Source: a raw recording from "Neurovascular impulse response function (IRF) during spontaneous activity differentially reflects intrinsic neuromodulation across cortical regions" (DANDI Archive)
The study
The authors image the dorsal cortex of awake, head-fixed mice during spontaneous activity, recording neuronal calcium, a neuromodulator sensor (norepinephrine or acetylcholine) and hemoglobin together with pupil and whisking, to ask whether neurovascular coupling depends on neuromodulation and arousal.

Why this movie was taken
It is one of many resting runs, not chosen for its content; it may be uneventful. Female Thy1-jRGECO1a mouse, no stimulus. One hemisphere, front up, midline at right; single cells not resolved. Four simultaneous panels, brighter meaning more: 1) calcium (jRGECO1a dF/F, -8.2 to +9.1%); 2) acetylcholine (GRAB-ACh dF/F, -3.2 to +3.7%); 3) total hemoglobin change (blood volume, -0.8 to +1.6 uM); 4) deoxyhemoglobin change (-2.6 to +2.0 uM). Processed change-from-baseline movies, lightly smoothed, two 10 Hz frames averaged (0.2 s per frame), 0 to 37.4 s; black is outside the brain mask. Vessel outlines or dimming in panels 1-2 can be artefacts. No scale. Whisking rises at about 12-18, 19.5-22.5 and 24-25.5 s; pupil is about 0.25 of eye diameter at first, larger from about 12 s, peaks (0.39) at 21-22.5 s and returns by about 30 s.

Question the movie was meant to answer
How do calcium, acetylcholine and hemoglobin signals vary over time and across the cortex, and how do they relate to each other and to changes in pupil size and whisking?

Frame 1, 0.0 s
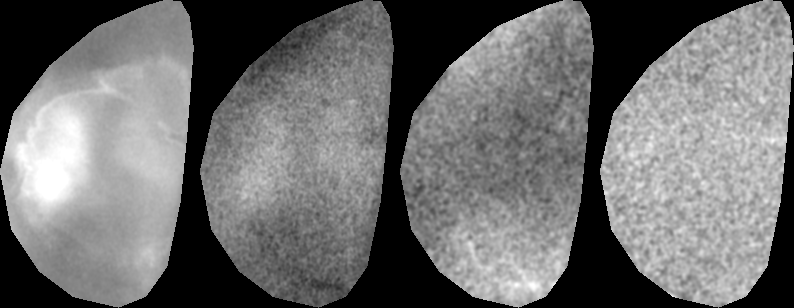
The dorsal cortex of an awake mouse at rest is filmed here through four linked signals. In Thy1 mice, jRGECO1a sits mainly in excitatory pyramidal neurons, so its signal reports their pooled calcium, including dendrites and axons in the upper layers. GRAB-ACh reports acetylcholine released largely by basal forebrain axons, which are generally more active when the pupil dilates and the mouse whisks. Active neurons, interneurons and astrocytes relax arterioles, so total hemoglobin usually rises about a second or more later, and inflowing oxygenated blood then washes out deoxyhemoglobin. The run asks whether this coupling shifts with arousal.

The mouse is now in a quiet state, with a small pupil, yet a large pyramidal population is firing together in lateral mid-hemisphere, probably whisker or face somatosensory cortex, with a weaker active zone near the midline. The sharp lines along its front edge follow vessels and are probably not neural. Acetylcholine is only modestly higher across the central cortex than in front and back. Blood volume is low over the active patch and higher in posterior cortex, and deoxyhemoglobin is nearly uniform. The vessels may not yet have answered this burst; the posterior blood volume could reflect earlier activity, which the movie did not capture.

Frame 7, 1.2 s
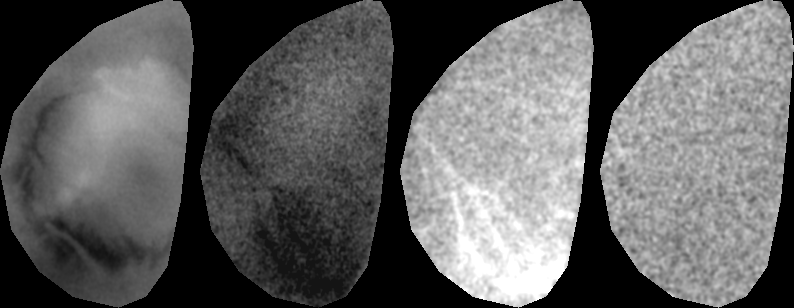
Activity passes between cortical regions within about a second, and the vessels begin to answer. The lateral burst fades, partly rekindles at 0.4-0.6 s, and overlaps a brief, strong burst in posterior cortex, probably visual and retrosplenial areas. By 0.8 s the posterior neurons have fallen quiet, and calcium then sinks low there and along the lateral margin while a weaker active zone persists in central and frontomedial cortex. This burst-then-silence resembles the slow up and down states of quiet wakefulness.

Total hemoglobin rises across the hemisphere, most in posterior cortex, where branching surface vessels stand out from about 0.8 s. These are probably dilating pial arteries, lagging the posterior burst by roughly half a second, although blood volume was already higher there. Deoxyhemoglobin dips only slightly, so washout has barely begun.

Acetylcholine signal falls, fitting low arousal, but the deepest drop overlaps the blood-volume rise, so residual hemoglobin absorption may exaggerate it.

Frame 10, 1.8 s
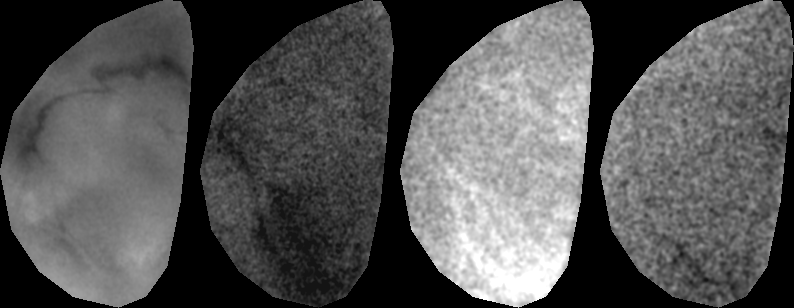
Posterior cortex completes a down state and switches back on. Its pyramidal calcium, already low, sinks to its deepest level medially at 1.4-1.6 s, then rebounds across the whole area within about 0.2 s, strongest near the posterior midline. Blood volume there stays high through the rebound, so hemoglobin absorption alone cannot explain the deep trough; synchronous neuronal silence followed by recurrent re-excitation is likelier. Central and frontomedial activity fades as a lateral patch rekindles at 1.6 s, leaving calcium more even by 1.8 s.

The vascular response matures: the posterior arterial branches stay sharp until 1.6 s, then blur into a diffuse blood-volume increase, perhaps as downstream small vessels fill. Deoxyhemoglobin now falls across the hemisphere, with thin posterior lines, probably veins, lowest: fresh oxygenated inflow is outpacing oxygen use.

Acetylcholine signal bottoms posteriorly around 1.6 s and recovers slightly as the blood-volume peak eases, strengthening the suspicion of hemoglobin contamination.

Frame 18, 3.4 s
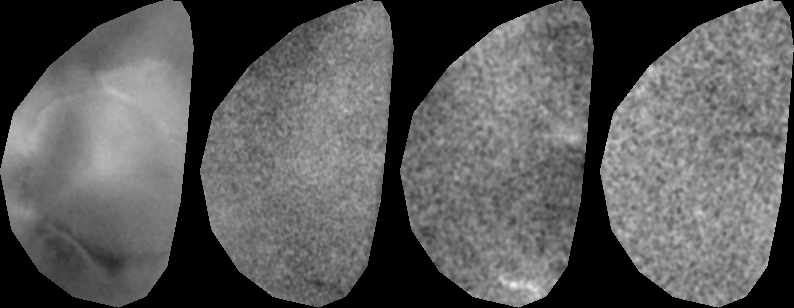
The vascular response to the opening bursts now winds down. Total hemoglobin falls across the hemisphere, leaving high blood volume mainly in a thin vessel at the posterior edge. Deoxyhemoglobin is lowest near 2.0 s, in posterior vein-like lines, then recovers only partly by 2.8 s, as expected when arterioles regain tone and extra inflow subsides. The posterior rebound, which holds a posterior-central patch active to 2.2 s, produces no clear second rise in blood volume.

Pyramidal neurons keep cycling: posterior and medial cortex fall quiet at 2.6-2.8 s, posterior-central cortex reactivates by 3.2 s, and activity is strongest centrally at 3.4 s while posterior cortex dims again. The sharp vessel-edged lines darken as calcium falls and brighten as it rises, so they probably exaggerate the surrounding neural change rather than mark separate events; the broad trough is more credible.

Acetylcholine signal recovers by 2.4 s as blood volume drops, consistent with contamination. Yet it dips again at 2.6-2.8 s, with calcium, while blood volume keeps falling. Blood volume therefore cannot explain everything; calcium crosstalk, movement or a brief cholinergic fluctuation remain possible.

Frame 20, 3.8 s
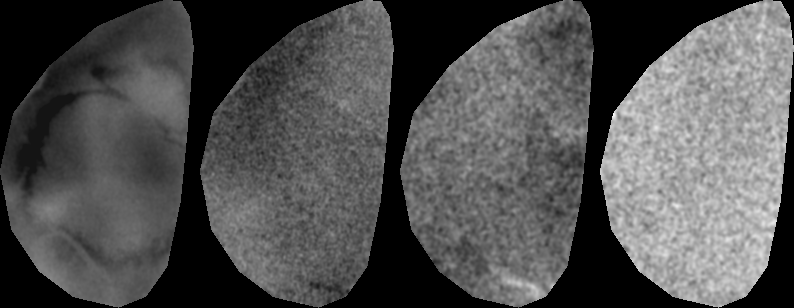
The central active zone collapses into a down state within about 0.4 s. Pyramidal calcium falls first in lateral cortex, at 3.6 s, then across the centre and most deeply near the mid-midline, while frontomedial cortex, probably secondary motor, stays relatively active. A small posterolateral patch remains active and the posterior trough partly fills, so regions are still switching out of step. The near-black lateral arc sits at the display floor and follows a vessel path, so only the broader lateral decline is credible as neural silence.

Deoxyhemoglobin climbs across the hemisphere while total hemoglobin stays low, especially medially. Inflow has probably dropped enough for oxygen extraction to outpace delivery, a common post-hyperemia undershoot, though such a uniform rise could include a systemic or baseline component.

Acetylcholine signal sinks anterolaterally, where blood volume is not raised and deoxyhemoglobin is not selectively higher. Its overlap with the calcium drop suggests falling cholinergic tone, crosstalk or movement.

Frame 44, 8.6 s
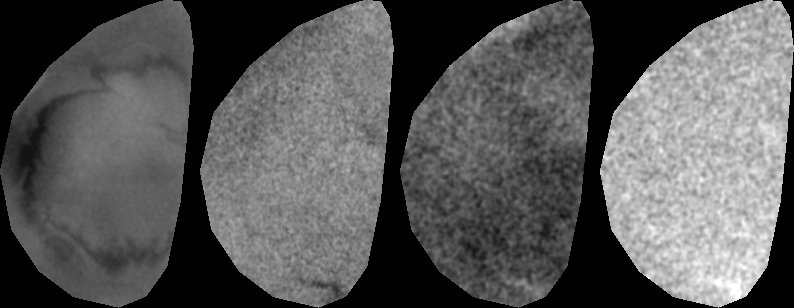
Pyramidal neurons alternate between up and down states across much of the hemisphere, region by region. Central and lateral cortex are active at 4.6 s and deeply quiet at 5.4 s, while an anterolateral frontal strip, probably motor cortex, bursts. Activity appears farther back along the lateral cortex at 6.2 s, and lateral cortex, probably somatosensory, fires strongly at 6.8 s before activity spreads evenly by 7.0 s and the frontal strip dims. The swings are weaker at 7.8-8.6 s.

Blood volume falls posteriorly by 5.4 s, and deoxyhemoglobin peaks then, highest at the caudal edge, suggesting reduced inflow with continued oxygen extraction; it eases to about 6.4 s and stays fairly high. Frontal-edge blood volume climbs after the local burst to a peak near 6.6 s, about 1.2 s later, which is consistent with neurovascular coupling. By 8.6 s blood volume is lower over most of the cortex.

GRAB-ACh closely mirrors the calcium map at 5.4 s, including the frontal bright spot and central trough, and echoes the lateral burst at 6.8 s. With no delay between them, crosstalk or shared movement is the likelier reading, though local acetylcholine release remains possible. The sensor's more even recovery by 8.6 s precedes whisking and pupil dilation, so it need not signal arousal.

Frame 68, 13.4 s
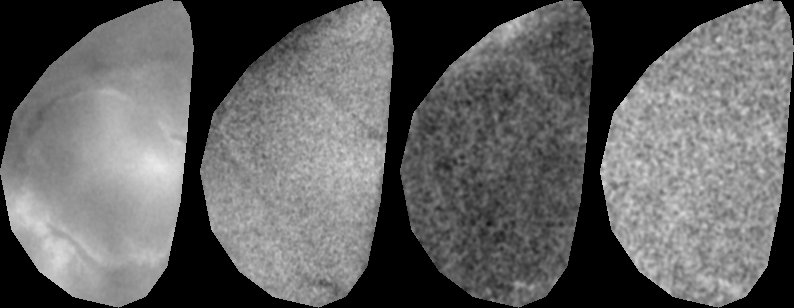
Arousal begins to reshape the cortex. Until 12.6 s, while the mouse is mostly quiet, pyramidal activity stays weak and patchy: a central patch at 9.4 s, lateral patches at 10.2 s, a brief anterolateral frontal burst at 10.6-10.8 s, and another lateral patch at 12.6-12.8 s. By 13.4 s, with whisking under way and the pupil larger, calcium is up over most of the hemisphere, strongest near the mid-midline, probably retrosplenial or medial parietal cortex, and in posterolateral cortex. Motor-sensory feedback and ascending arousal input could both drive this.

Blood flow first dips while the mouse is still at rest: total hemoglobin reaches a trough near 10.6 s and deoxyhemoglobin peaks near 11.0 s, so oxygen extraction briefly outpaces delivery without whisking. Frontal-edge blood volume then rises by 11.2 s, soon after the frontal burst, fitting local coupling. Deoxyhemoglobin stays high to 11.8 s, then falls everywhere. Its fall is visible by 12.6 s, before the large calcium rise, with little increase in blood volume, so faster flow or a systemic change is likelier than a local response to the 13.4 s burst.

GRAB-ACh dips frontally at 9.4 and 11.8 s, then rises by about 1% between 12.4 and 13.0 s. This rise comes with the onset of whisking and before the large calcium burst, so crosstalk alone fits it poorly and early cholinergic recruitment is probable. By 13.4 s its medial excess again resembles the calcium map.

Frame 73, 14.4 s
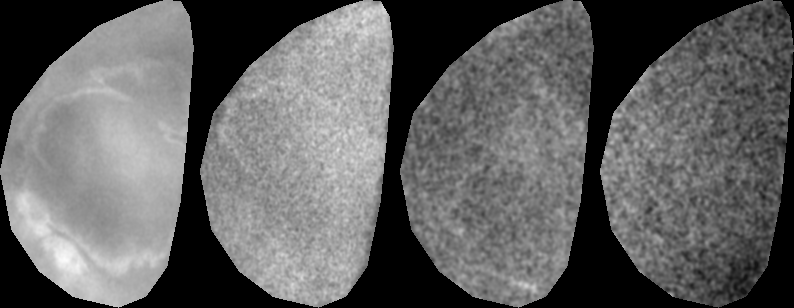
Arousal now appears to engage acetylcholine and blood flow together. GRAB-ACh rises over about a second until most of the hemisphere is high, filling in the dim frontal cortex last. At 13.6 s it still echoes the medial calcium burst, but it stays high as that burst fades by 14.2 s. Rising blood volume would tend to dim the sensor, so widespread cholinergic release during whisking is now more convincing than crosstalk alone, although movement could contribute.

Pyramidal activity redistributes: central-lateral cortex quiets while the posterolateral patch strengthens to about 14.2 s.

Total hemoglobin climbs from 13.8 s, most in central-medial cortex and a posterior vessel, as frontal-edge blood volume eases. Deoxyhemoglobin drops, fastest after 14.0 s and deepest posteromedially, so inflow is outpacing oxygen use. The medial response fits coupling to the recent burst, but washout is weaker near the brighter posterolateral patch. Venous drainage toward the midline or an arousal-related vascular response probably also shapes it.

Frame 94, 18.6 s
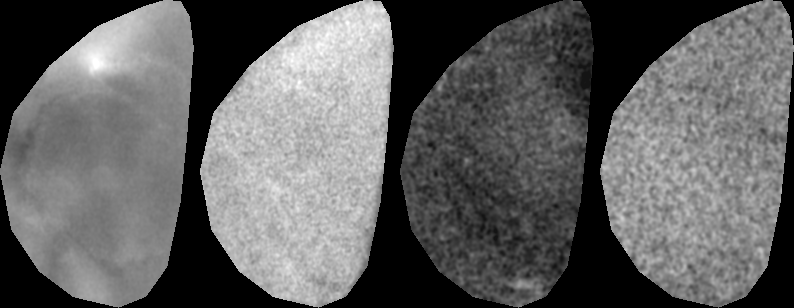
Pyramidal activity becomes nearly hemisphere-wide early in this whisking bout, and acetylcholine tone climbs to its peak with it. Calcium is highest at 14.6-14.8 s, strongest in central-medial and posterolateral cortex; GRAB-ACh more than doubles from 14.4 to 14.8 s and stays near its peak to 15.4 s, especially frontally. Frontal blood volume drops sharply at the same time, so less hemoglobin absorption probably exaggerates that peak, and calcium crosstalk may add to it. The sensor is still broadly elevated at 16.4 s, when much of the blood volume has recovered, so sustained cholinergic release is likely.

The vessels do not simply follow local firing. Blood volume falls within about half a second of the widespread activity, most frontomedially, and deoxyhemoglobin turns upward from 14.8 to 15.8 s before easing again; arousal-linked noradrenergic constriction could contribute but is not measured here. Medial blood volume recovers to a peak near 16.6 s, about a second after strong medial firing ends, fitting delayed neurovascular coupling. Blood volume falls widely and deoxyhemoglobin rises again by 18.6 s, so reduced inflow is likely.

Lateral and central neurons reactivate at 17.2-17.4 s as the posterolateral patch weakens. At 18.4-18.6 s, in the gap between whisking bouts, anterolateral frontal cortex bursts over a central-lateral trough, much as at 5.4 s. GRAB-ACh remains high everywhere with a modest frontal excess, which suggests a calcium-like echo riding on raised cholinergic tone.

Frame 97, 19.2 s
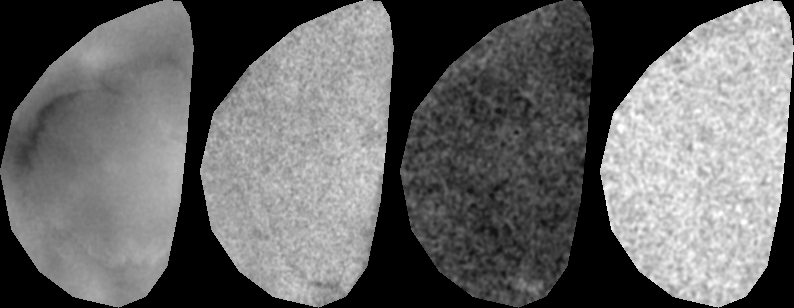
Blood oxygenation falls across the whole hemisphere in the pause between whisking bouts. Deoxyhemoglobin climbs steeply and almost evenly within 0.6 s, erasing the last medial low, while total hemoglobin stays low, dipping posterocentrally at 18.8-19.0 s and recovering only slightly by 19.2 s. With no added blood volume, oxygen extraction is probably outpacing a reduced inflow. Such a uniform rise does not follow the patchy neural activity, so widespread constriction or a systemic change in flow is likelier than local oxygen demand.

The frontal burst holds until 19.0 s, then largely collapses within about 0.2 s, as pyramidal activity builds along the mid-midline and the posterolateral contrast evens out. The lateral dark arc again follows a vessel, so only the broader lateral quieting is credible.

GRAB-ACh holds until 19.0 s, then declines, most in the frontal strip as its burst ends, though it is not low. The extra frontal loss probably reflects calcium crosstalk. The wider decline, with blood volume barely changed, makes falling cholinergic tone between bouts plausible, but the shift in hemoglobin oxygenation could also affect the sensor's fluorescence.

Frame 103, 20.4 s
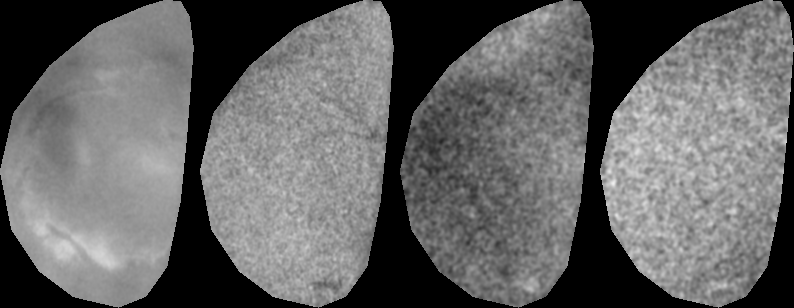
Whisking resumes, and cortical activity shifts from front to back while blood flow recovers. Anterolateral frontal neurons flare again at 19.4 and 19.8 s. By 20.0 s they fall quiet as posterolateral cortex, probably higher visual or posterior parietal areas, bursts along with a weaker medial zone. The posterolateral burst persists to 20.4 s; the dark line through it is a vessel.

Total hemoglobin is still low at 19.4 s, then rises first along the frontal edge and later medially, while lateral cortex stays low. The frontal rise follows the burst seen at 18.6 s by about a second, fitting neurovascular coupling. Deoxyhemoglobin stays high until 19.8 s, then falls broadly, reaching its lowest frontomedially and posteromedially by 20.4 s: washout is resuming. Posterolateral vessels have not clearly answered yet.

GRAB-ACh declines to about 20.0 s, especially frontolaterally, then recovers slightly. Renewed whisking therefore brings no immediate cholinergic surge, though rising blood volume may dim the frontal sensor.

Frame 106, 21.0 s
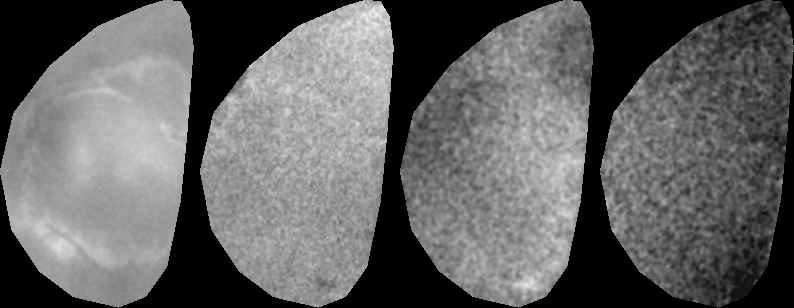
Renewed whisking now comes with a hemisphere-wide inflow of oxygenated blood. Deoxyhemoglobin drops steadily at every step, fastest and deepest along the midline and in posteromedial cortex, while total hemoglobin rises across medial, central and posterior cortex; lateral cortex lags.

Medial pyramidal neurons burst at 20.6 s, peak at 20.8 s with central cortex and a small lateral patch, then ease by 21.0 s as activity evens out. Posterolateral activity fades but persists. Medial blood volume was already rising before this peak, so the burst cannot have started the response; the weaker medial activity since 19.2 s, an arousal-related vascular drive, or both are likelier. The breadth of the washout favours a shared component.

GRAB-ACh climbs, most at the frontomedial tip, near the pupil's maximum. This fits delayed cholinergic recruitment, but frontomedial blood volume is falling, so reduced absorption may exaggerate it, as at 15.2 s. Deoxyhemoglobin also falls there, so lower volume does not mean poorer oxygenation; draining venous blood could explain both.

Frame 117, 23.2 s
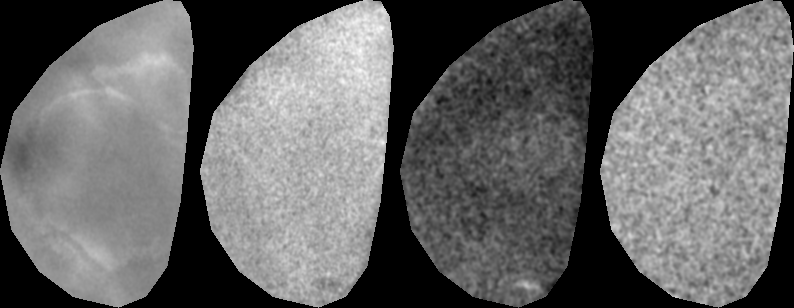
Acetylcholine tone peaks late in this whisking bout as the blood-flow response reverses. Pyramidal activity is nearly hemisphere-wide at 21.4-21.6 s. Medial-central neurons then fade by 22.0 s, while lateral and posterolateral cortex stays active until 22.4 s before quieting; central cortex is also quiet by 23.2 s. GRAB-ACh climbs frontomedially to 21.8 s, is high across the hemisphere at 22.4 s, then eases by 22.8 s, around when whisking stops. Vessel lines in the sensor signal and the broad calcium peak suggest some contamination. Yet the sensor peaks after calcium and declines while blood volume stays low, so neither crosstalk nor reduced absorption alone explains it; cholinergic release during arousal remains likely.

Deoxyhemoglobin is lowest at 21.4 s, posteromedially and at the mid-midline, then climbs fastest from 22.0 to 22.8 s until it is near baseline and fairly even. Total hemoglobin drops from 21.8 s, most frontally. As at 18.6-19.2 s, inflow is probably being withdrawn hemisphere-wide. The drop begins just after the broad calcium peak, while neurons are only starting to quiet, so lost firing is unlikely to trigger it given the usual vascular delay; arousal-linked noradrenergic constriction or a systemic change is a better guess.

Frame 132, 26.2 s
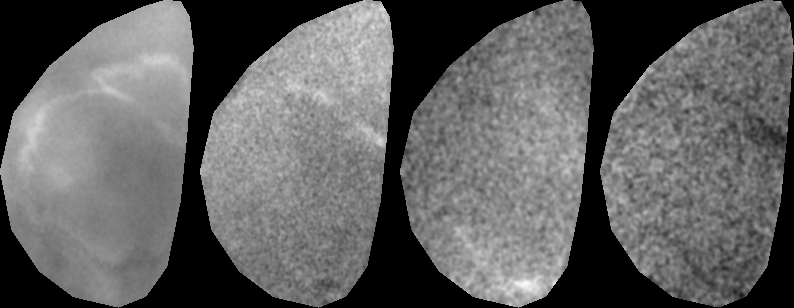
Blood flow swings from withdrawal to renewed inflow during the third whisking bout. Total hemoglobin bottoms near 23.6 s while deoxyhemoglobin keeps climbing, staying high at 24.2-24.8 s, as expected if oxygen extraction outpaces delivery. Blood volume then rises from about 25.0 s, and by 25.6-25.8 s is highest across medial, central and posterior cortex; deoxyhemoglobin falls throughout, to its lowest in this interval at 26.2 s, including a medial vein-like line.

Pyramidal neurons burst along the mid-midline at 24.4 s and across posterior cortex by 24.6-24.8 s. The largest blood-volume rise comes in these same regions about a second later, fitting neurovascular coupling. Activity then persists in lateral and anterolateral cortex, where blood volume rises less, while medial-central cortex quiets. Even so, deoxyhemoglobin falls everywhere, so an arousal-linked or systemic drive probably adds to the local response.

GRAB-ACh declines to about 24.0 s, supporting falling cholinergic tone after the earlier peak. It rises briefly and broadly by about 1% at 24.6 s, together with the calcium burst, and is low again by 25.4 s. Crosstalk probably supplies much of this rebound, so a cholinergic surge with this bout is uncertain. The later posterior-central dimming may be exaggerated by returning blood, and the bright line near the midline overlaps the deoxyhemoglobin-poor vessel, indicating hemoglobin contamination there.

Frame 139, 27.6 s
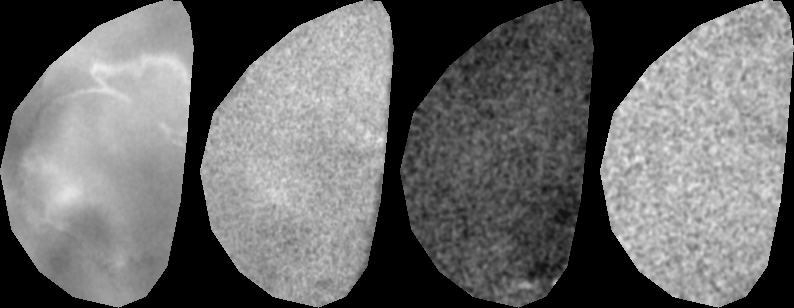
The third inflow reverses across the whole hemisphere soon after whisking stops, while the pupil is returning toward its resting size. Total hemoglobin drops sharply by 26.4 s, then more slowly, ending lowest in posteromedial cortex. Deoxyhemoglobin climbs at nearly every step until it is high and even, with posterior cortex and the medial vein filling in last. Oxygen extraction is probably outpacing a shrinking inflow again. The repeat of the 18.6 and 22.0 s withdrawals suggests a shared vascular rhythm or arousal-linked constriction.

Lateral pyramidal neurons stay active throughout this fall, so local firing does not prevent it. The deeper posteromedial loss does follow medial quieting, fitting a local contribution. At 27.6 s a posterolateral burst appears, central activity rises and the frontal trough of 26.8-27.4 s fills; vessels have not yet answered.

GRAB-ACh loses its frontomedial excess and evens out, showing no surge. Its line fades with the deoxyhemoglobin-poor vein, confirming contamination, and a faint patch at 27.6 s echoes the calcium burst, so crosstalk remains possible.

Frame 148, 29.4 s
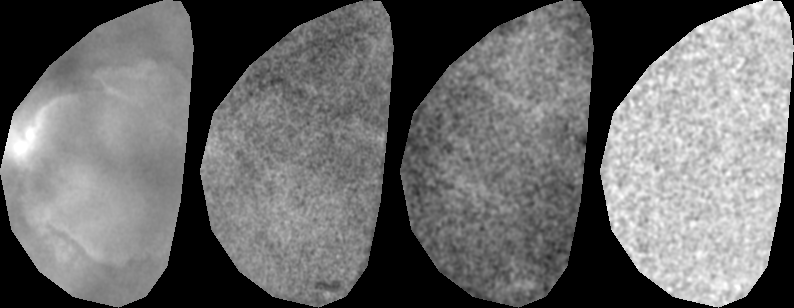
Acetylcholine tone subsides as the pupil nears its resting size, and the cortex returns to the regional bursting seen early in the run. Anterolateral frontal neurons fire strongly at 28.0-28.2 s and flare again, more weakly, until 29.0 s, while lateral-central cortex becomes active at 28.4-28.8 s. The frontal strip is quiet by 29.2 s, and at 29.4 s a sharp burst appears at the lateral margin, probably lateral somatosensory cortex, though its arc-shaped extension follows a vessel.

Total hemoglobin recovers clearly from about 29.0 s, and branching frontomedial vessels, probably dilating pial arteries, stand out at 29.2 s. This is about a second after the frontal burst, fitting neurovascular coupling with little whisking. Deoxyhemoglobin nevertheless climbs to about 29.0 s and stays high, so washout has not begun.

GRAB-ACh briefly echoes the frontal burst, then falls everywhere, deepest frontally. The decline starts before blood volume rises much, supporting lower cholinergic tone, but returning frontal blood probably exaggerates the later dimming.

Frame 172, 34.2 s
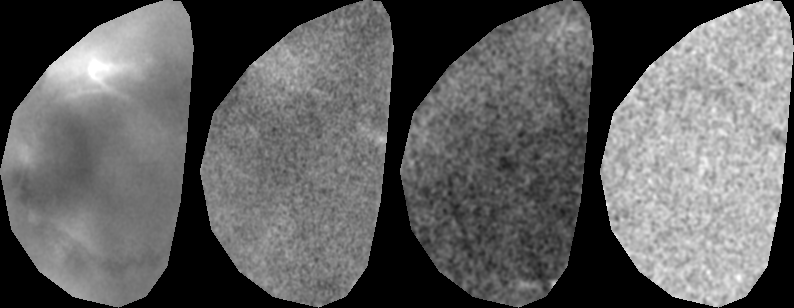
Local neurovascular coupling shows clearly at rest. Blood volume first peaks broadly at 29.8 s, with branching arteries in frontomedial and lateral cortex, after the frontal and lateral-margin bursts of the previous two seconds, then subsides. Pyramidal activity moves from the lateral margin to a lateral-central patch and the frontal strip at 30.2 s. The lateral margin then fires very strongly for over a second (30.6-31.8 s), with weaker frontomedial activity, and most of the cortex is quiet by 32.6 s. Blood volume rises laterally and frontomedially to a peak at 32.8-33.2 s, nearly two seconds after the middle of that long burst, while less active posteromedial cortex has lost volume. At 34.2 s the frontal strip bursts over a central-lateral trough, as at 5.4 and 18.6 s.

Deoxyhemoglobin behaves more globally. It drops by 30.2 s, completing the delayed washout, climbs from about 31.2 s to a peak near 32.6 s, even over the volume-rich lateral cortex, then eases. This cycle runs without clear whisking, so arousal-linked constriction is not required; a shared vascular or systemic rhythm fits better.

GRAB-ACh follows the calcium highs at 31.0 and 34.2 s and sinks frontolaterally at 32.6-33.0 s, where blood returned, so crosstalk and absorption probably dominate.

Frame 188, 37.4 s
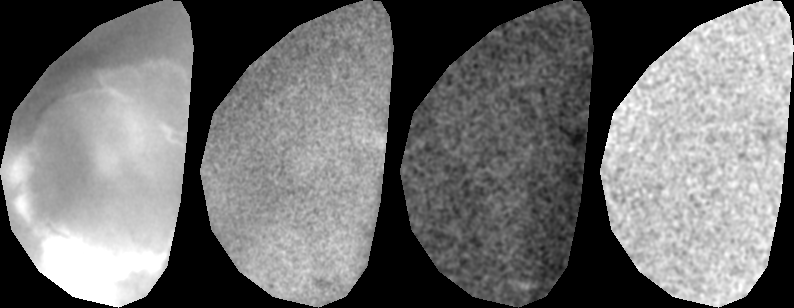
Posterior cortex passes from a down state into the most widespread intense burst of this run. The frontal strip quiets by 35.0 s while small lateral and posterolateral populations flare at 34.8-35.2 and 35.8 s. Posterior neurons fall silent at 36.4 s and a posterolateral patch restarts weakly at 36.8 s. At 37.2 s the lateral margin and a central zone are active while posterior cortex is still quiet; within 0.2 s posterior cortex, probably visual and retrosplenial, exceeds the display range. The recording ends there, so how long the burst lasts is unknown.

Frontal blood volume stays raised and peaks near 35.0 s, about a second after the frontal burst, again fitting local neurovascular coupling. Medial and posterior volume is then lowest, partly recovers by 36.4 s, and declines again. Deoxyhemoglobin completes one more hemisphere-wide cycle at rest: it eases at 34.8 s, peaks near 35.8 s, dips at 36.4-36.6 s and is rising again at the end. Vessels have not answered the final burst.

GRAB-ACh dips frontally as blood returns, consistent with absorption. At 37.4 s it jumps by about 1.4% in posterior cortex, in almost exactly the map of the calcium jump and with no delay. Crosstalk from the calcium indicator is therefore the likeliest explanation; in a similar two-indicator system, jRGECO1a was found to leak into the channel used for GRAB-ACh (PMC11177117). Brief local acetylcholine release cannot be excluded.

